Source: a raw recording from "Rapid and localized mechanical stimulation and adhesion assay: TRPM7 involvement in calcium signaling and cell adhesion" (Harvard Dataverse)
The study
The authors vibrate the soft gel beside human umbilical vein endothelial cells (HUVECs) with a glass probe and record intracellular calcium. One series varies gel coating; the other compares siRNA against TRPM7, an ion channel with a kinase domain, with non-targeting siRNA.

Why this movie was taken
It is one of many single-field recordings, in the TRPM7 siRNA group (electroporated 2 days earlier), collected to compare treatments; it was not chosen for what it shows. Fibronectin-coated 20 kPa polyacrylamide, 37 C, 40x widefield. Left: DIC. Right: same field, YPet/ECFP ratio of the Cameleon calcium sensor (higher = more calcium); log colour scale, blue <=1.5, cyan 2.0, green 2.7, yellow 3.7, red >=5. Brightness follows sensor fluorescence; colour in dim areas is unreliable. 24 frames over 573 s, unevenly spaced: 30 s apart to 180 s (frames 1-7), a gap to 284 s (frame 8), 5-8 s apart to 333 s (frame 16), then 30 s apart. The stimulus falls in the gap: probe set about 6 µm from the cell edge, briefly vibrated (about 207 Hz), lifted. The vibration is not filmed and probe position not logged. Pixel size about 0.4 µm (inferred). Fluorescence smoothed and background-subtracted; no bleach or drift correction.

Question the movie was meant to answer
Does the calcium ratio differ before and after the stimulus in this cell and, if so, where and for how long?

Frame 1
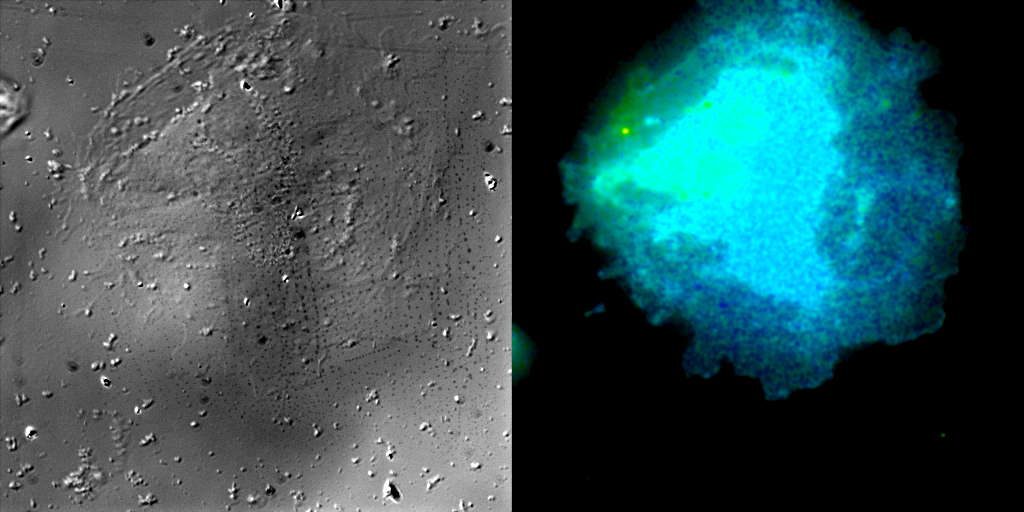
This is a single spread endothelial cell held to a soft gel by integrins bound to fibronectin, with actomyosin pulling on those adhesions. In endothelial cells generally, cytosolic calcium is kept low by pumps into the ER and out across the plasma membrane. Vibrating the gel beside a HUVEC can raise it through stretch-activated membrane channels, followed by IP3-driven release from the ER [PMC3203865]. TRPM7 is a candidate here: its channel passes magnesium and calcium, and its kinase can act on myosin IIA [PMC4197629]. This cell received TRPM7 siRNA, but the frame cannot show how much protein remains. The coming gel vibration tests whether the cell still turns substrate movement into a calcium signal; Cameleon reports this because calcium binding increases FRET from ECFP to YPet.

The cell is firmly spread, roughly 160 µm across, with a granule-rich centre and a thin, scalloped lamella, but it is not evenly at rest. The ratio sits near 2 through the thick, sensor-rich body, about 2.1 toward one pointed side, and reaches about 2.4-2.7 in a patch some 15 µm wide in the thin ridged margin beside it. Sensor signal is weaker there, yet the rest of that strip reads near 2, so the patch is probably a small local calcium rise rather than an effect of dimness. The tiny bright spot within it is not safe evidence, and the strip might still belong to an overlapping neighbour. No wave front crosses the body. One frame cannot show whether this pattern is steady.

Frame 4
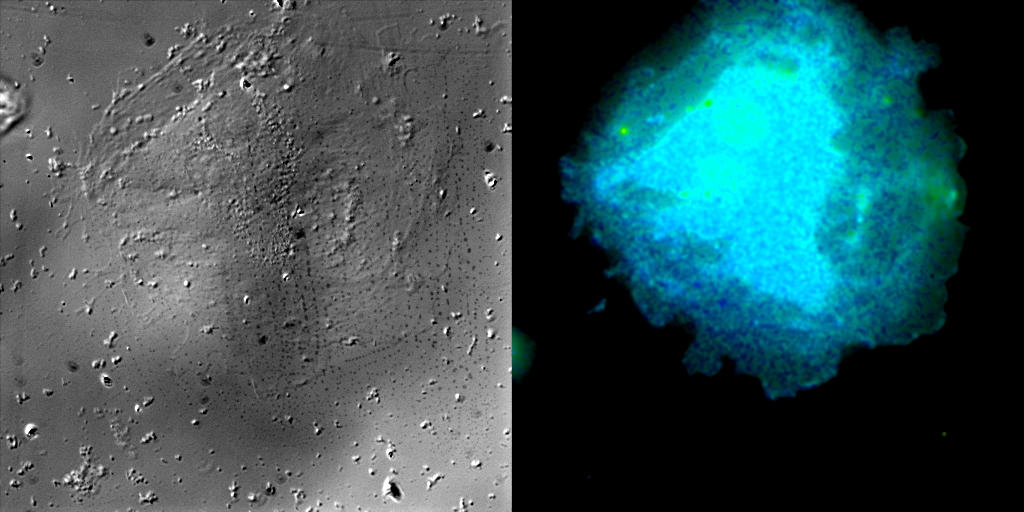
The cell's calcium is not fixed at rest: before any vibration, one local rise subsides while another appears on the opposite side. By the recording schedule these frames are 30, 60 and 90 s. The ridged margin falls from about 2.4 to 2.0 by 30 s, and the neighbouring pointed end from about 2.1 to 2, and both stay low. Because the sensor-rich pointed end falls too, the earlier elevation was probably real calcium being cleared by ER and plasma-membrane pumps.

Over the same 30 s, the flank opposite the pointed end gains a higher-ratio patch at its margin, rising from about 1.9 to 2.3. It peaks near 2.4 at 60 s and is weaker but still present at 90 s. This may be brief local entry or store release, but sensor signal there is weak, so it is less secure. The lamella between flank and pointed end stays low, no wave crosses the body, and the cell stays spread.

Two rounded central areas remain slightly high, possibly nuclei, where the sensor may read differently. Any post-stimulus response must exceed this spontaneous variation.

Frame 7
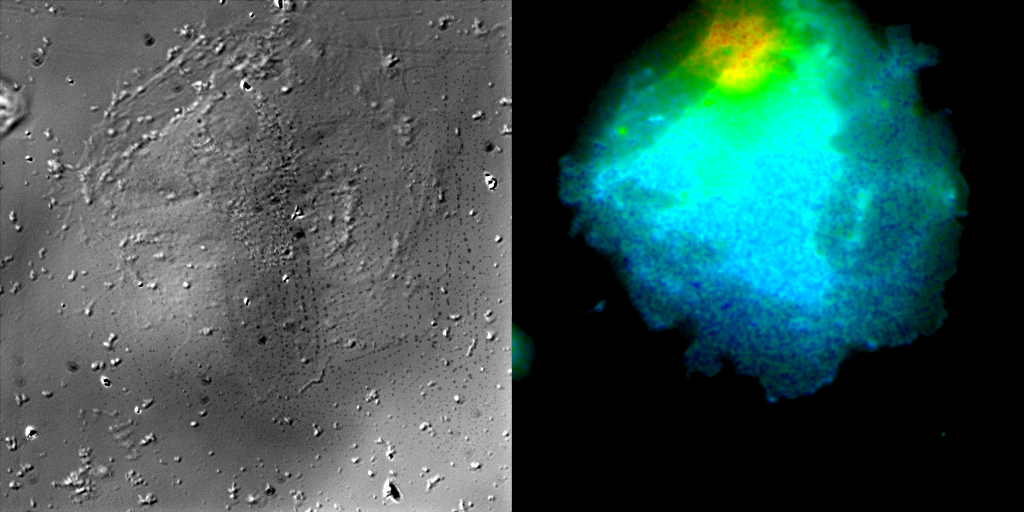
The cell starts a strong local calcium rise on its own, before the vibration. The body is quiet through 150 s by the recording schedule; in the next frame, 180 s, a focus near the ridged margin reaches about 4, falling smoothly to about 2.7 and then to baseline across the upper body. The raised zone is roughly 50-60 µm wide. The far lamella on the opposite side stays at baseline, and the flank patch fades slowly, to about 2.1. The focus includes sensor-rich cytoplasm, so this is a secure signal, far larger than the earlier drift.

A graded fall around one source suggests calcium released through IP3 receptors, or entering through membrane channels, and spreading while buffers and pumps hold it back. The movie cannot separate these sources, or say whether the front is still advancing. Far from the focus, a thin ridge sharpens along the edge of the far lamella at 180 s, probably a ruffle; since calcium is at baseline there, this edge activity does not need a local rise.

The rise spans both the body and the dim strip, which weakens the overlapping-neighbour suggestion, though coupled cells remain possible. A hot spot after stimulation would therefore not, by itself, demonstrate a response.

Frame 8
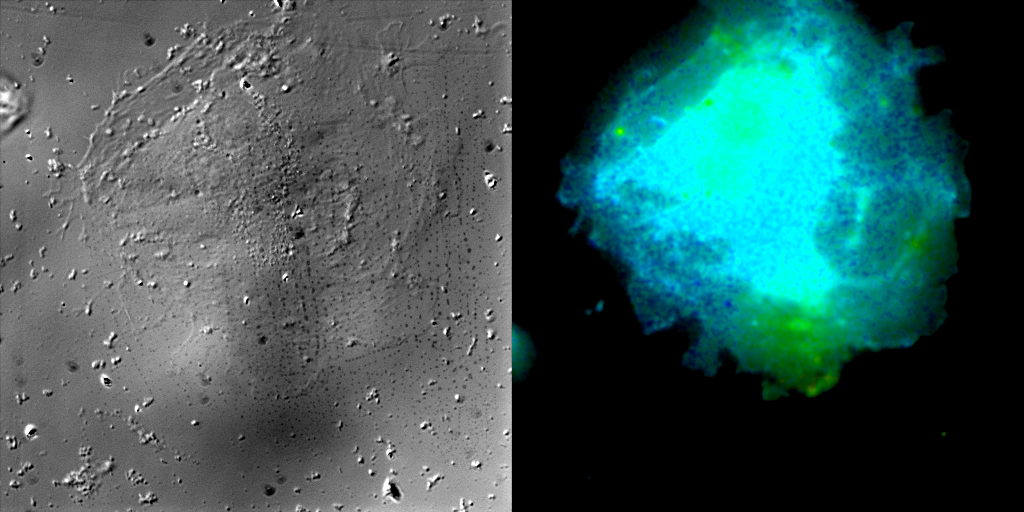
The far lamella has a local calcium rise in the first frame after the vibration, 284 s by the recording schedule. The ratio reaches about 2.6 over a patch roughly 35 µm across and 3 or more at its edge, from a resting 1.9 at 180 s; a separate, weaker focus near 2.4-2.6 lies along the flank. This is the edge that faced the probe: loose particles on the gel just beyond it have been swept away or moved since 180 s, and the probe's shadow there is darker and more compact. The place and timing therefore fit local calcium entry or store release where the gel moved most, although onset lies in the unfilmed 104 s.

The ridged-margin focus has fallen from about 3.8 to 2.2 in that gap, cleared by pumps and buffers. The upper rounded central area reads slightly above its earlier level. The body is otherwise within about 3% of its resting ratio, so the response, if it is one, has not become cell-wide at this time. In HUVECs with intact TRPM7, such vibration usually raises calcium over the whole cell, and local rises dominate when stretch-activated channels, ER release or actomyosin are blocked [PMC3203865].

The ridge on the lamella edge has flattened, though focus may contribute. A spontaneous event inside the gap remains possible, because this cell had already fired on its own, and the flank had been active earlier.

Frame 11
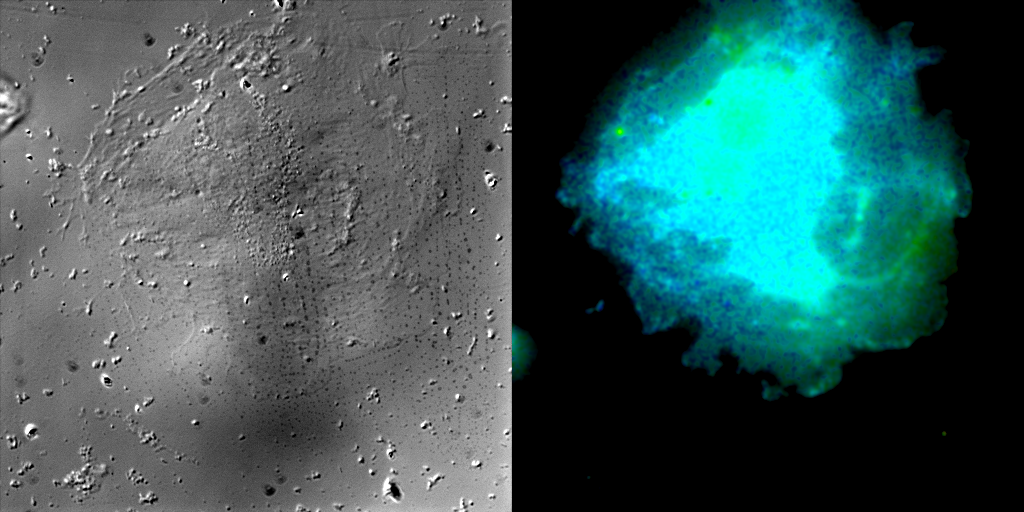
The cell is clearing the far-lamella calcium rise while its flank becomes more active. These frames span about 10 s by the recording schedule (289 to 299 s). The lamella ratio falls smoothly from about 2.6 at 284 s to 2.35, 2.2 and 2.1, so the excess halves in about 10 s, with the outermost edge coming down from about 2.8 to 2.1. Membrane pumps would work well in such a thin sheet, helped by ER uptake and dilution into the body. Such a steady decline suggests that the supply had largely stopped by the first frame after the vibration.

The flank behaves differently: it rises from about 2.4 to 2.6 by 289 s and stays near 2.5-2.6. Its hottest point remains in the same place, just inside the margin, which suggests continuing local entry or release rather than calcium drifting over from the lamella. The body shows no wave.

The lamellar rise is therefore a candidate response at the edge facing the probe. A local response despite TRPM7 siRNA is possible, but this cell's spontaneous activity prevents firm attribution.

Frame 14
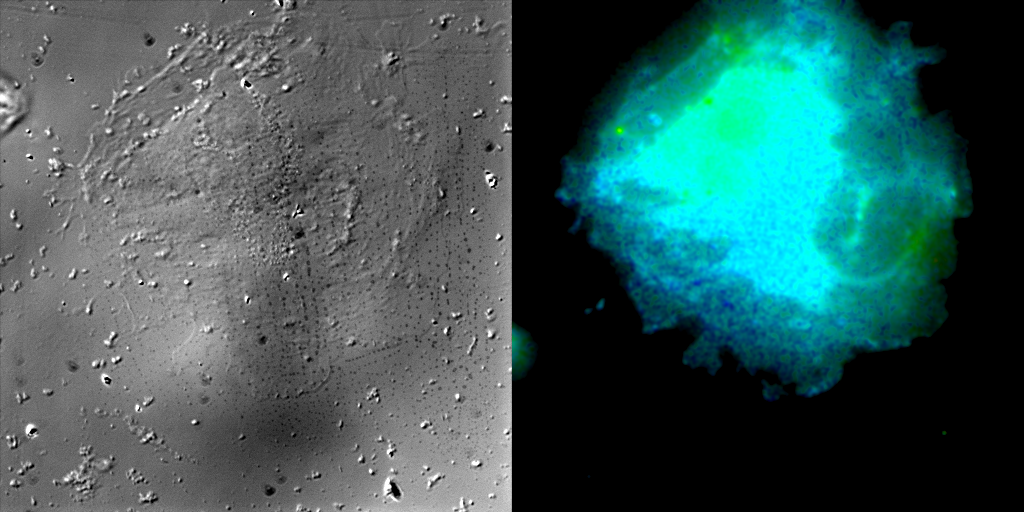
The cell finishes clearing the far lamella while calcium begins climbing slightly at the opposite end, over about 13 s by the recording schedule (305 to 318 s). The far lamella falls from about 2.1 to 2.0 and then 1.9, so extrusion and ER uptake now outpace any supply there. The flank instead holds a plateau near 2.5-2.6 at the same margin. A passive remnant should fade in such thin cytoplasm, as the lamella's did, so this supports continued local entry or repeated release, although its sensor signal is weak.

The upper body rises a little by 318 s: about 2.3 near the ridged margin, but only 2.06 in the cytoplasm further in, with the two probable nuclei at 2.1-2.2. The middle of the body does not change and no front crosses it from the lamella, so an independent source is more likely than a travelling wave. This region also fired before the vibration, so its renewed activity may be spontaneous.

As calcium returns to baseline, the lamella edge raises a thin curved ridge, clear by 311-318 s and probably a ruffle. The same edge carried ridges before the stimulus without a local rise, so the two are not tightly linked.

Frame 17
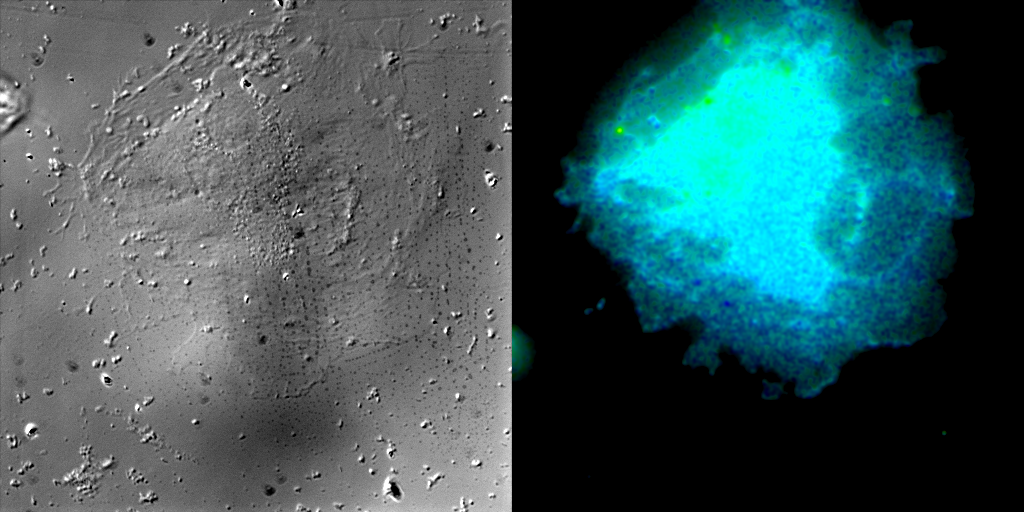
The cell ends its flank calcium signal, so the inferred supply there has stopped or fallen below clearance. By the recording schedule these frames are 325, 333 and 363 s. After about 30 s on a plateau near 2.5-2.6, the flank drops to about 2.2 by 325 s and 1.9 by 333 s, with only a faint marginal remnant that is gone by 363 s. So rapid a loss after a flat plateau fits channel closure or an end to release, followed by membrane-pump extrusion and ER uptake. It does not spread inward as a wave.

The strip near the ridged margin stays near 2.25 and eases to 2.1 by 363 s, with the upper cytoplasm near 2.05 and the nuclei at 2.1-2.2, so the renewed climb did not grow into another spike like that at 180 s. A brief, weak release is likely.

The ridge on the far-lamella edge thickens and stays through 363 s while calcium there is at baseline, so this probable ruffling follows, or is independent of, the lamellar rise. The candidate post-stimulus activity therefore ended about 50 s after the first post-vibration frame, but its cause remains uncertain.

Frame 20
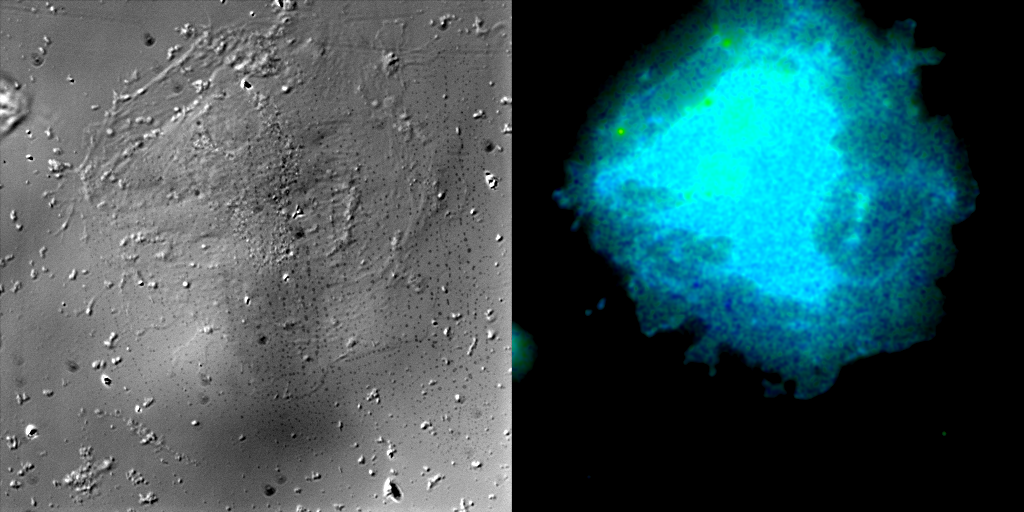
The cell settles into a low-calcium state, with no new spike, patch or wave from 393 to 453 s by the recording schedule. The upper cytoplasm eases by only about 1%, to just under 2.0, the value it had before the first spike, while the far lamella and flank stay at baseline near 1.9. Pumps are probably balancing resting leak, with the last of the small upper-body rise being removed. YPet bleaching would also lower the ratio, but the decline stops at the pre-stimulus level, which favours clearance.

The two probable nuclei fall with the cytoplasm, from about 2.1 to 2.05, keeping the same small offset they had at the start. Nuclear calcium usually follows cytosolic calcium closely, while probe affinity can differ inside the nucleus [PMC8467696], so this is more likely a steady difference in sensor reading than trapped calcium.

The far-lamella ridge flattens, and by 453 s a short new one marks the lamellar corner next to the flank, with no calcium rise. The earlier transients leave no obvious retraction of the cell. This quiet spell shows that any response was brief, but it cannot identify its trigger, since the cell was also quiet between spontaneous events.

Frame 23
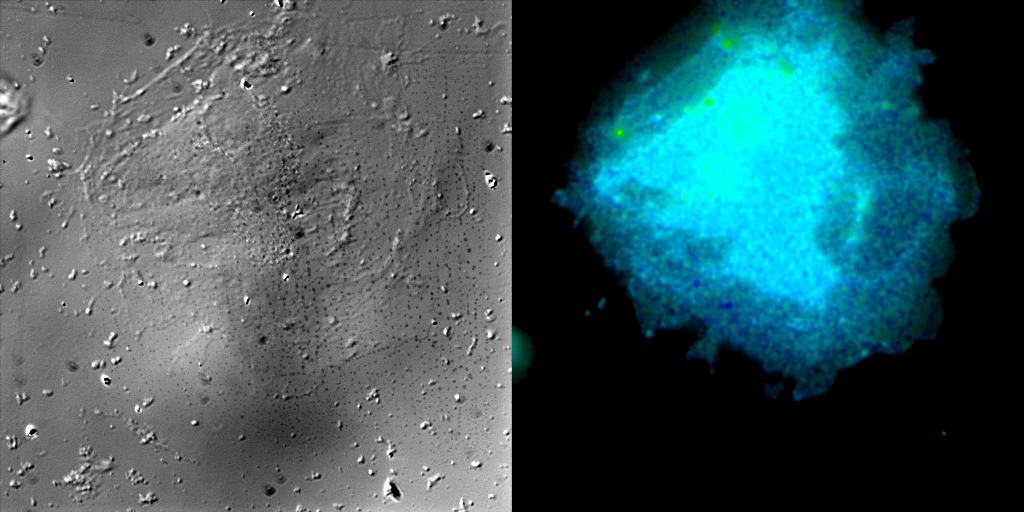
The cell holds its low resting calcium from 483 to 543 s by the recording schedule, with no new spike, patch or wave in the body, flank or far lamella. Resting leak and removal by ER and membrane pumps therefore appear balanced. The body cytoplasm is level just under 2, as it was before the first spike, which makes bleaching an unlikely cause of the earlier decline and favours clearance of the last small rise. The two probable nuclei stay at about 2.05 against this flat cytoplasm, further evidence for a steady difference in sensor reading.

The cell's edge is not still. A thin lip on the upper flank keeps creeping outward while the margin below it draws back slightly, and a short ridge comes and goes at the lamellar corner next to the flank, all without a ratio rise. Protrusion and ruffling therefore continue at resting calcium.

The activity seen after the vibration was thus local and brief. About three quiet minutes show no sustained phase, but cannot separate vibration from spontaneous firing, or reveal what TRPM7 loss changed.

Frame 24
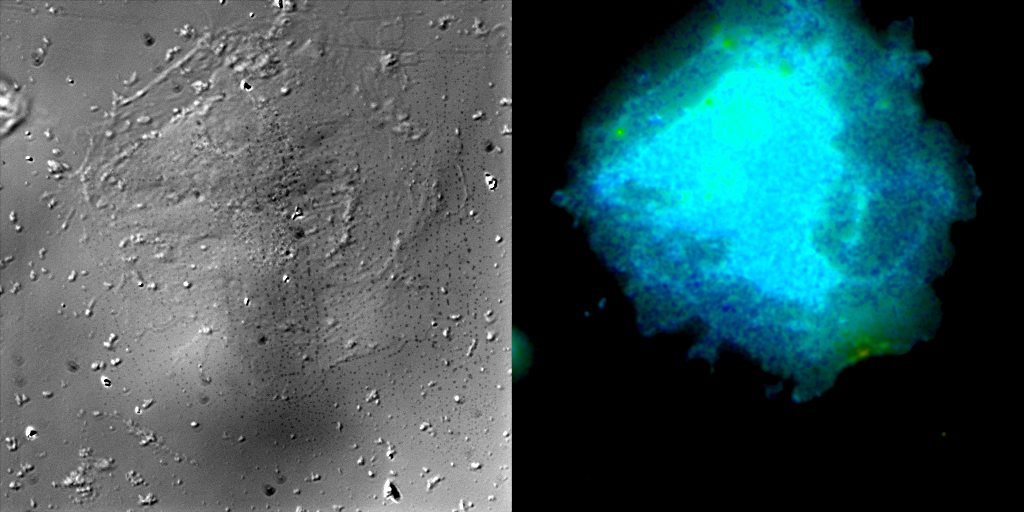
The cell breaks its quiet spell in the last 30 s: calcium rises at the corner of the far lamella next to the flank. The ratio reaches about 3.3 along a short stretch of edge and falls inward to about 2.3 over a patch some 25 µm long and 10-15 µm deep. That gradient favours entry or store release at the margin, held local by buffers and pumps. Sensor signal is weak there, but the smooth, coherent patch is far above earlier flicker. The body stays near 2, so no wave has crossed it.

In DIC a thin ridge, probably a ruffle, now runs along the same edge. Shorter ridges were already there in the preceding two minutes at resting calcium, so edge activity came before this rise and lengthened with it. Membrane tension could have opened channels, or calcium could have driven myosin to reinforce the ridge; timing this coarse cannot decide. In other cells, myosin II traction alone evokes local Piezo1 calcium flickers, more often at the periphery [PMC6685976].

Nearly 290 s after the first post-vibration frame, and about 25 µm from the lamellar patch seen then, this rise is probably spontaneous. It weakens attribution of the earlier lamellar rise to vibration. Its duration and any TRPM7 role remain unknown.

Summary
This spread endothelial cell pulls on the gel through adhesions, while pumps and ER uptake keep cytosolic calcium low. Channels or ER stores can raise it locally. Times are from the recording schedule, with frame labels in brackets where they differ.

Before vibration, the ridged margin dropped from about 2.4 to 2.0 by 30 s (25 s), and a weak patch appeared on the opposite flank, peaking near 2.4 at 60 s (50 s). At 180 s (149 s) a focus near the ridged margin reached about 4, grading down to a body near 2.

At 284 s (174 s), the first frame after vibration, that focus had mostly cleared and the far lamella read about 2.6, with 3 or more at its edge. Its excess halved in about 10 s and reached baseline by about 318 s (324 s). The flank rose to about 2.6, held a plateau, then fell to baseline between 318 and 333 s (324-374 s). The upper body had a small rise, then quiet until 543 s (548 s). At 573 s the lamellar corner beside the flank rose to about 3.3. No event became a cell-wide wave.

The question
The movie answers this partly. The ratio does differ between the last frame before the stimulus and the first after it: the far lamella (1.9 to 2.6) and flank (1.9 to 2.4) are higher at 284 s (174 s) than at 180 s (149 s), while the ridged-margin focus is lower and the body changes by only about 3%. The lamellar rise was gone within about 35 s of that frame and the flank within about 50 s. Onset is hidden in the 104 s gap.

The place supports a response. The probe's shadow lies just beyond the far lamella from 0 s, and across the gap it darkens and loose particles there are swept away, so the lamella was the edge facing the stimulus. Two non-targeting siRNA cells filmed the same day, quiet beforehand, also show a rise at one edge in the first post-stimulus frame, gone in about 15 s in one and about 2 min in the other. Against it, this cell's largest rise preceded vibration, its flank was already active at 30-150 s, and another lamellar rise came at 573 s. A local vibration response is therefore likely in the far lamella but not proven, and the flank is less certain.

One siRNA-treated cell cannot show TRPM7's role. Three other TRPM7 siRNA cells varied: two showed no clear edge rise and one a rise that spread over the body.

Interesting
1. Calcium rises arise at separate margins (ridged margin, flank, far lamella, lamellar corner) and stay local. The cell may have independent peripheral signalling sites; in other cells, myosin II traction evokes local Piezo1 flickers without external force [PMC6685976]. I am confident of the pattern but not its source. Image faster in TIRF, then compare calcium-free medium, IP3-receptor block and channel inhibitors.

2. Edge ridges and calcium are only loosely linked. Ridges form on the lamella at baseline calcium (0-90 s, 180 s, 318-393 s), and short ridges mark the corner for about two minutes before its 573 s rise. Ruffling may raise the chance of channel opening, but is neither sufficient for a rise nor simply its result. Confidence is moderate on the timing and low on cause, because focus could contribute. Co-image actin and membrane, and test myosin II or Arp2/3 inhibition.

3. Two rounded central areas keep a ratio about 0.05-0.1 above the cytoplasm even when it is flat, and the nuclear regions of comparison cells do the same. The cell may be binucleate, with Cameleon reading differently in nuclei; overlapping cells are possible. Confidence is moderate. Use a DNA and junction stain, and calibrate the sensor with ionophore.

